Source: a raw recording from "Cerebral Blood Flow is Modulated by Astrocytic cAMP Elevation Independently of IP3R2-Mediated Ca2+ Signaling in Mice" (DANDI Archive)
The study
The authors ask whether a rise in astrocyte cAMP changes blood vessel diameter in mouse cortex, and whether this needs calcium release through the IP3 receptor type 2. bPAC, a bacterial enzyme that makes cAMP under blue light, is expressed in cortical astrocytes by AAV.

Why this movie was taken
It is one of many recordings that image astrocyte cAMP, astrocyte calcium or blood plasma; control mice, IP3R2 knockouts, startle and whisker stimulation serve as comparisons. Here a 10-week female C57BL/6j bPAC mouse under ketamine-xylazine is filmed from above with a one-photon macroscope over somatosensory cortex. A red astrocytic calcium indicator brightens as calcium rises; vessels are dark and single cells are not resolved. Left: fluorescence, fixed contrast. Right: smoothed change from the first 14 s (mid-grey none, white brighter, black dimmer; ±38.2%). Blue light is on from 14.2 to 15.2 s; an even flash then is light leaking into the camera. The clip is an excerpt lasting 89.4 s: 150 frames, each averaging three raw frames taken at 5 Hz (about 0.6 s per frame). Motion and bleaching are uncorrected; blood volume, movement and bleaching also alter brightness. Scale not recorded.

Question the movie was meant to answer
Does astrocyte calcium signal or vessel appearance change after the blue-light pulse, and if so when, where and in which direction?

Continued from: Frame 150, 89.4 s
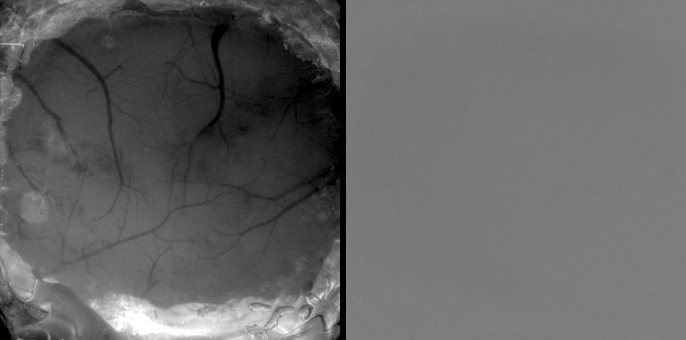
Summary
Astrocytes cover the cortex and wrap its vessels. bPAC lets blue light make cAMP inside them, bypassing their receptors. Up to 13.8 s they were at rest, with pooled calcium-indicator signal and vessel widths steady. The flash at 14.4 s was largely leaked light. By 15.0 s the cortex was outgrowing the leak, first in mid-window, and it kept brightening after the light went off, to a peak at 16.2 s of about 43% beside the rounded patch, 31% mid-window and 19 to 22% on the far side. The non-cortical rim then followed the cortex weakly, at about 10 to 13%, probably by scattered light. There was no visible wave. Signal turned by 16.8 s, fell to about a quarter of its peak by 22.2 s, then declined slowly: the far side was 2 to 4% above rest from 25.8 to 37.2 s, and nearly all the cortex was within about 1% by 71.4 s. By 89.4 s it sat about 2% below its start, partly at least through bleaching. cAMP probably triggered calcium entry or release, which pumps then outpaced even though bPAC was probably still active. The surface vessels kept their apparent width throughout.

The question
Mostly. Astrocyte calcium-indicator signal increases across the whole cortex, outlasts the leak (15.6 and 16.2 s), turns by 16.8 s, and decays through 18.6 and 37.2 s to near baseline by 71.4 s. Its rise in darkness favours real calcium. A control mouse given 3 s of blue light showed only the leak, and 200 ms in this same mouse was followed by a larger rise, so blue-light brightening of the indicator is unlikely and dependence on bPAC likely, though that is one control animal and cAMP was not measured. The change map saturated beside the patch, but the raw view did not. Vessel outlines in the change map reflect brighter parenchyma. Surface trunks stay within about 2% of their resting width, which does not exclude capillary or deep changes. One wild-type recording cannot test IP3R2.

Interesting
1. Mid-window cortex led at 15.0 s, but from 15.6 s the cortex beside the rounded patch was highest through peak and tail. Blue-light dose may set the start, and bPAC or indicator expression the size. I am confident of the pattern but not its cause. Mapping expression and light, and varying pulse strength, would test this.

2. The rounded patch is bright at rest, responds about two thirds as strongly as the tissue beside it, and decays in proportion. It may contain unresponsive fluorescence, such as overlying tissue, or astrocytes with high resting calcium or little bPAC. I favour background fluorescence, with low confidence. Histology and two-photon imaging would distinguish these.

3. The decline has fast and slow phases, and starts while bPAC is probably still active. Astrocytes might adapt to cAMP or clear calcium in two stages. The time course is clear; its mechanism is not. Simultaneous cAMP imaging, repeated pulses and IP3R2 knockouts would help. The signal was still falling faster at the end than before the pulse, so a stable reference fluorophore is needed to separate bleaching from an undershoot or added blood.

